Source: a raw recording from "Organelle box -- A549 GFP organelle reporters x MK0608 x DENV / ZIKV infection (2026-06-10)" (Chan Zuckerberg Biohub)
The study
Live A549 human lung adenocarcinoma cells carrying one GFP organelle marker and one mCherry virus reporter per well were filmed with or without dengue or Zika virus, and with MK-0608, an inhibitor of viral genome replication, or its solvent DMSO.

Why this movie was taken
It is one of many fields in the collection, not chosen for its content. It shows well C2: dengue virus added, DMSO vehicle, no antiviral. Top left: GFP-TOMM20, mitochondrial outer membrane. Top right: label-free phase, one plane. Bottom left: mCherry pAL40, a dengue infection sensor; from general knowledge, such sensors are anchored in the endoplasmic reticulum and are designed to move into the nucleus when cut by the viral protease. Bottom right: merge, GFP green, mCherry magenta. Spinning-disk confocal, 0.352 µm per pixel. Four frames, at 0, 6, 12 and 18 h after the first; filming began a few hours after virus addition, dose not given. GFP is a maximum projection that may miss part of the cell depth. Fluorescence is reduced in size, with gamma 0.7 and fixed contrast; bright parts can saturate. Bleaching, drift and focus are uncorrected. Cells can move, divide or detach unseen between frames.

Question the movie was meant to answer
Over 18 h after dengue virus addition without antiviral, do the sensor's location, the mitochondrial network and the cells' appearance change, and if so when and in which cells?

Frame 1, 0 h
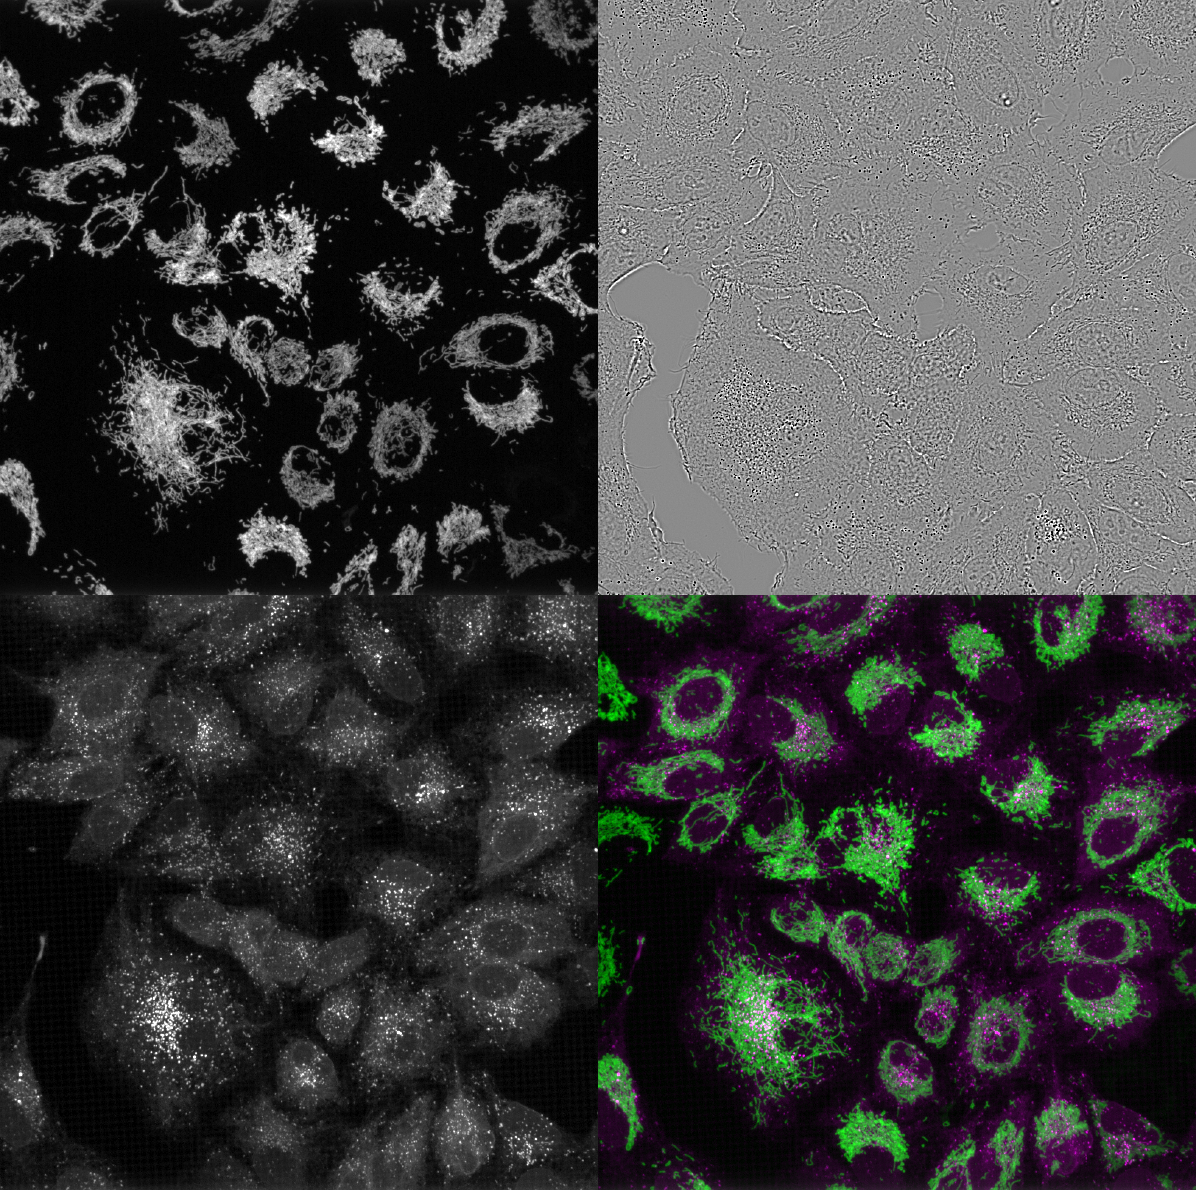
These A549 lung epithelial cells are still early in their encounter with dengue virus, and none shows a clear sign that the viral protease is active. Dengue enters by endocytosis, and its RNA genome is translated at the endoplasmic reticulum into a polyprotein. The viral protease NS2B-3 cuts that polyprotein, and should also cut the membrane-anchored sensor, releasing mCherry to the nucleus. With only DMSO present, nothing blocks genome replication, so the film tests whether and in which cells the infection gets that far.

For now the sensor forms a faint haze through the cell bodies, and no nucleus stands out strongly above its cytoplasm, though some are about as bright. Bright sensor puncta cluster beside many nuclei; they are probably lysosomes, where mCherry resists degradation, and so are not evidence of cleavage.

TOMM20 outlines mitochondria as threads and short rods, caging the nucleus or massed on one side of it. One very large, spread cell, possibly polyploid, has especially long tubules, while other cells also have scattered short pieces, so network shape already varies between cells. The sheet is nearly continuous, flat and well attached around a few cell-free gaps, with no widespread rounding. This is the baseline for each cell.

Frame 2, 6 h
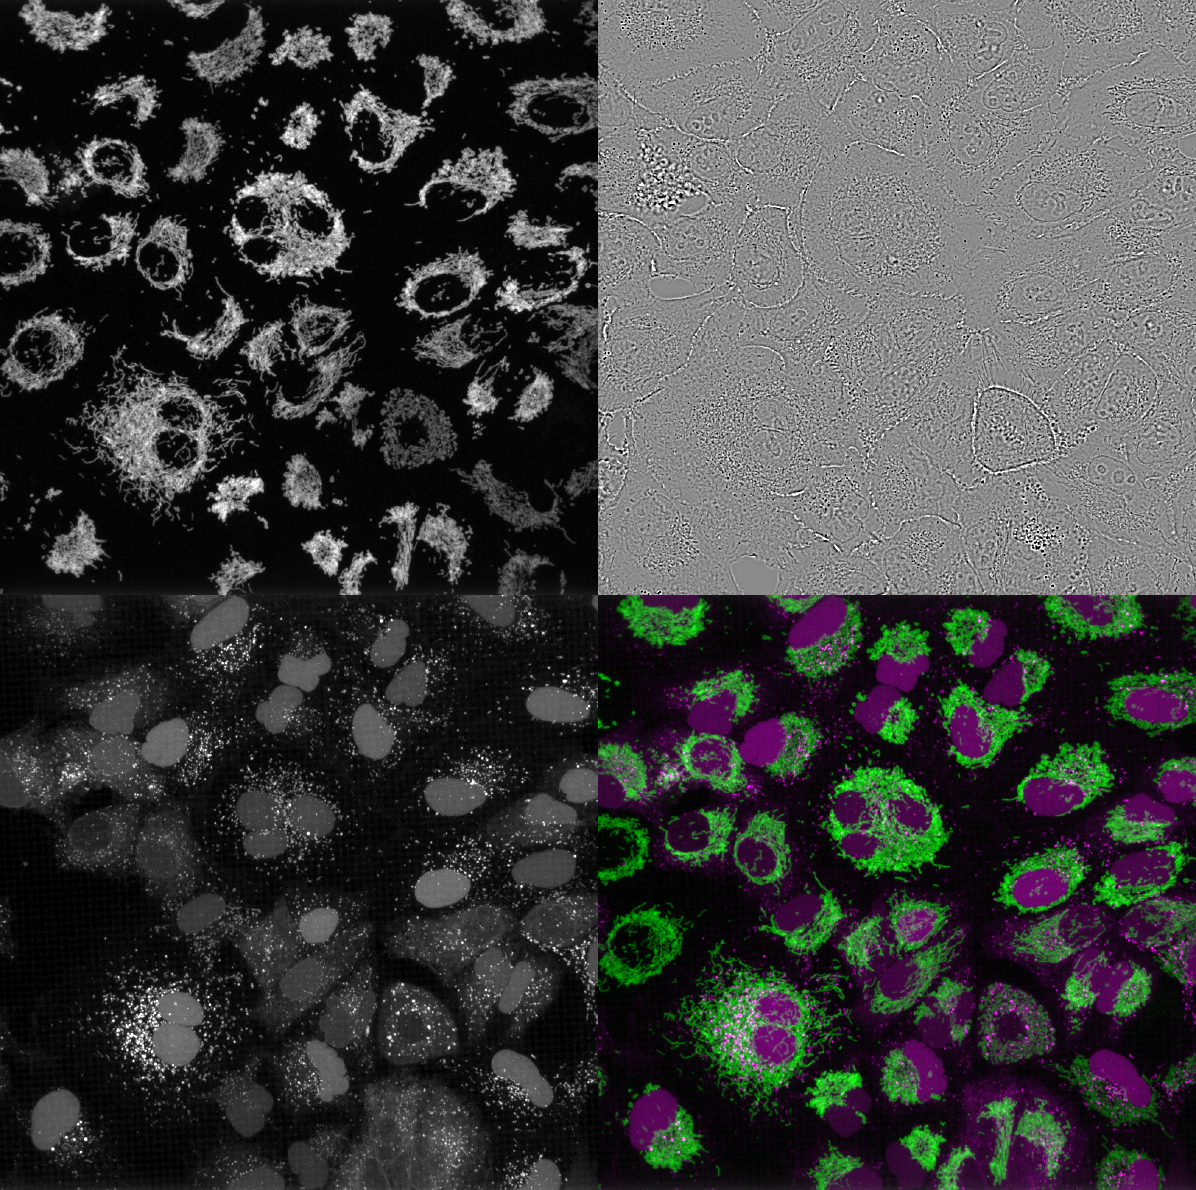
Dengue has now got far enough in most of these cells to make active protease. The sensor's mCherry fills sharply outlined nuclei while the haze around them has fallen, as expected if NS2B-3 cuts it from the ER and it is imported. With a similar ER-anchored sensor in other cells, import began about 8 h after dengue was added (PMC9640912). Nuclear signal varies, probably reflecting differences in infection timing or sensor level. A few neighbours, and a broad cell near the lower edge, still keep it mainly cytoplasmic, so they are later, weakly infected or uninfected. The perinuclear puncta persist, consistent with lysosomal mCherry.

Mitochondria in converted cells remain threads and rods around the nucleus, so cleavage precedes any obvious network collapse. Most filled nuclei are smooth ovals, but several are already notched or lobed. The giant cell keeps its long tubules and now shows two adjoining nuclear profiles; another has three, suggesting multinucleate or lobed nuclei. One cell has rounded, with short mitochondrial pieces and no filled nucleus: probably mitosis, though stress is possible. Elsewhere a coarsely granular body, probably a dying cell, has appeared on the sheet beside a small gap. Cells have spread over most of the large gap, so the sheet as a whole remains attached and motile.

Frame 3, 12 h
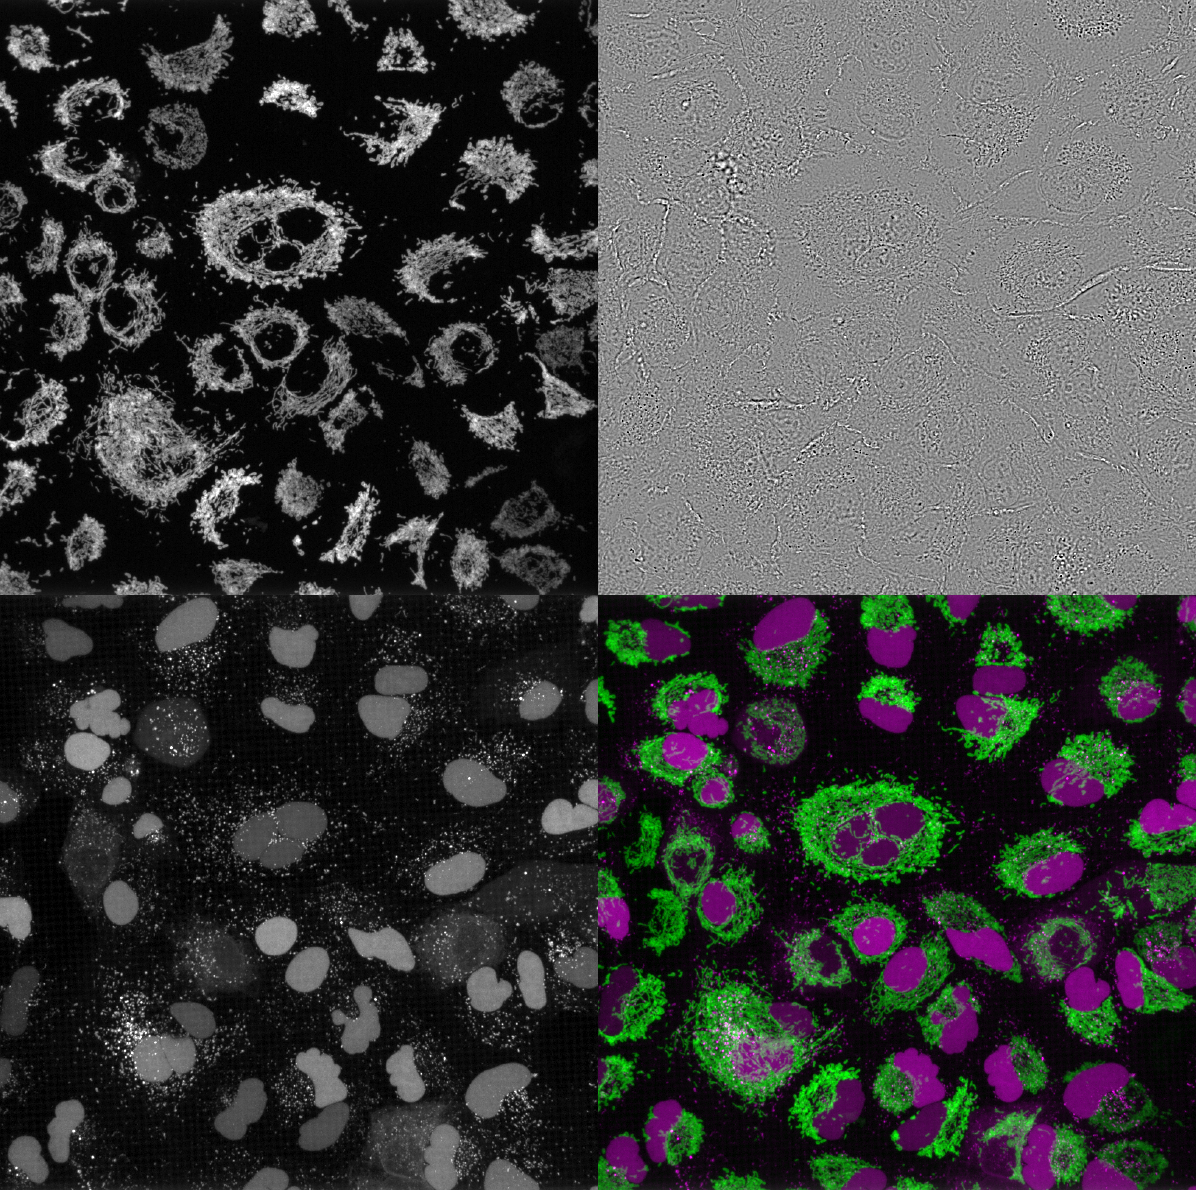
The protease signal has spread to most of the sheet. More nuclei are filled with mCherry, they are about 30% brighter than at 6 h on average, and the haze around them is nearly gone, so most intact sensor has probably been cut. A minority still keep it cytoplasmic, probably late, weakly infected or uninfected; a few cells have almost no sensor and cannot be scored. One rounded cell should not be counted with them. Its mCherry is spread evenly through the whole body and its mitochondria are short pieces in a broad ring, where a cell with a filled nucleus lay at 6 h. It is probably in mitosis, its nuclear envelope open and cut sensor mixed into the cytoplasm.

Nuclear lobing is deeper and somewhat commoner, rather than new. Several converted cells have kidney-shaped or many-lobed nuclei, often with mitochondria massed against one side. Zika gathers ER, actin, tubulin and vimentin beside the nucleus (PMC10754076, PMC10766649), and similar crowding here could indent it, but that is a guess. Uninfected A549 cells in this experiment also include lobed nuclei.

Mitochondria remain largely threadlike, without general fragmentation. The giant cell has drawn many outlying tubules into a denser mass, while the three-nucleus cell's mitochondria have spread into a broader ring. Two small cells have compact nuclei of about 80 µm², under half the usual area; they could be daughters or shrinking cells. A smaller granular remnant lies beside one of them. The remaining gaps have closed, with no widespread detachment.

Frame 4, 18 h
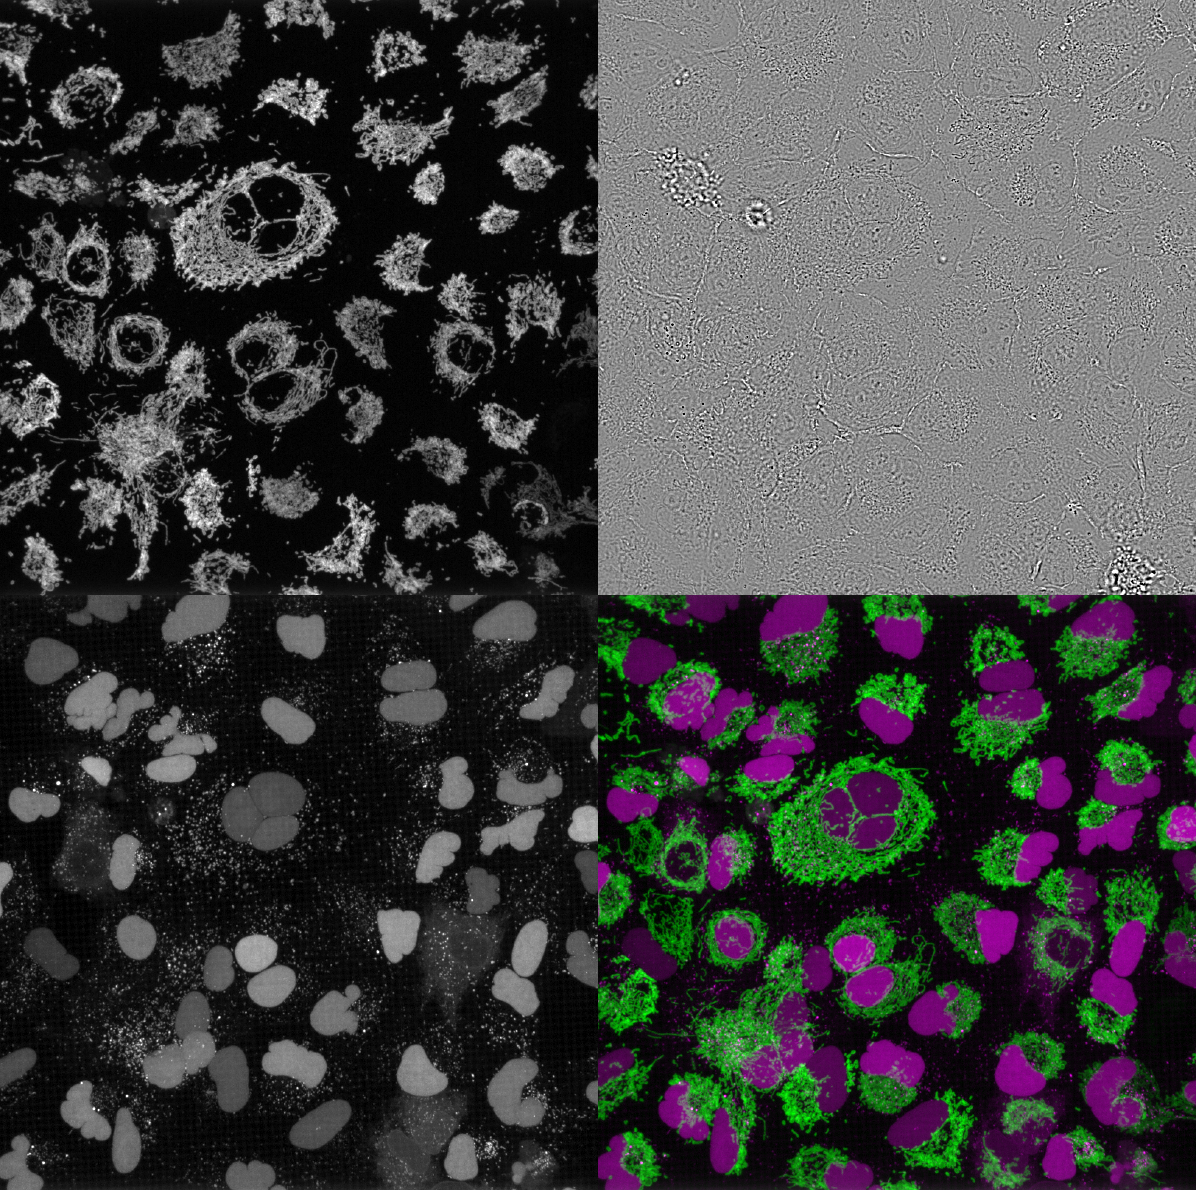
Protease conversion is now close to its plateau: nearly every scorable nucleus is filled with mCherry, with only about 10% further brightening since 12 h. About three cells that kept cytoplasmic sensor at 12 h still do, so they are probably uninfected or weakly infected rather than merely late.

The larger change is inside converted cells. More nuclei are deeply kidney-shaped or many-lobed, some curved around a hollow holding mitochondria and sensor puncta. A growing perinuclear replication compartment would fit, but the ER is not labelled, and uninfected A549 cells filmed alongside also have some lobed nuclei and one-sided mitochondria, so the shapes alone do not report infection. Where the probable mitotic cell lay at 12 h there are now neighbouring lobed, sensor-filled nuclei with similarly dim mitochondria. They may be its daughters, making division another possible source of lobing. The three-nucleus cell instead threads mitochondria along the seams between its enlarged nuclear profiles. Long strands trail from the giant cell, though some may belong to overlapping neighbours. Most networks remain threadlike, so widespread cleavage has not brought general fragmentation.

A few probably dying or dead cells stand out in phase. One coarsely granular body near the lower edge is new and holds small, round mCherry-filled fragments, suggesting a broken nucleus. A small round body without a filled nucleus is also new; a second granular one lies where granular material was already present earlier. The fate of the two compact-nucleus cells is unclear: a normal-sized filled nucleus now lies near one site and a small bright one near the other. Most of the sheet stays attached.

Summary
Dengue's RNA is translated at the endoplasmic reticulum into a polyprotein that NS2B-3 protease cuts. The sensor reports this activity by releasing mCherry to the nucleus. At 0 h the A549 cells held sensor as cytoplasmic haze and probably lysosomal puncta, with no clear conversion. By 6 h mCherry filled most nuclei while the surrounding haze fell. By 12 h filled nuclei were more numerous and about 30% brighter, and by 18 h conversion was near its plateau, with about three cells still cytoplasmic. Two uninfected DMSO fields kept their haze and showed no conversion, so the relocation depends on virus.

A few nuclei were already notched at 6 h; lobing deepened and became commoner by 12 and 18 h, often with mitochondria in the hollow. Replication compartments could cause this but are not labelled, and uninfected cells also have some lobed nuclei. Mitochondria stayed largely threadlike. Two cells, at 6 and 12 h, were probably in mitosis. The sheet closed its gaps and mostly stayed attached. A few granular or rounded bodies are probably dying cells; one such site was already present at 6 h, while one with a fragmented nucleus was new at 18 h.

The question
Partly answered. Sensor location changes clearly: most cells convert between the 0 and 6 h frames, more by 12 h, and nearly all scorable cells by 18 h. In one dengue field with MK-0608, conversion was absent or weak at 6 h, partial at 12 h and widespread at 18 h, so the drug appears to delay the signal rather than abolish it. Mitochondria show no general fragmentation, although dengue protease can cut mitofusins in A549 cells (PMC4696832). Mitochondrial masses became modestly more compact, with median area falling about 27% here and 18% in a sister field, against 3 to 13% in three uninfected fields. One-sided masses were present at 0 h and without virus, and crowding also changed, so this is weak evidence. Cell appearance changes modestly: nuclei become more lobed and a few cells die. The few comparison fields do not establish that dengue causes the nuclear or mitochondrial changes. Six-hour gaps also blur onset and make some cell identities uncertain.

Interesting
1. Nuclear lobing deepens after sensor conversion, and most converted nuclei in the MK-0608 field are smoother at 18 h. A replication compartment, reorganised cytoskeleton or faulty division could indent nuclei. Confidence is high for the shapes, low for the timing because unfilled nuclei are hard to outline, and low for the cause. Film mock, dengue and MK-0608 wells with a nuclear-envelope marker, then stain for double-stranded RNA, vimentin and tubulin.

2. About three cells keep cytoplasmic sensor from 12 to 18 h beside converted neighbours. They may have escaped infection, be protected by interferon, or carry a sensor that cannot be cut. Confidence is moderate that they persist, low on why. Stain the same cells for NS3 and an interferon-induced protein, and repeat with interferon signalling blocked.

3. Perinuclear sensor puncta dim by about 40% over 18 h, all of it after 6 h, while nuclei brighten. Uninfected fields dim by 11 to 33% without conversion, so bleaching or normal turnover explains part. Cleavage may also leave less sensor to reach lysosomes. Confidence is moderate for the dimming, low for any effect of cleavage. Co-image a lysosome marker and compare with an uncleavable sensor.

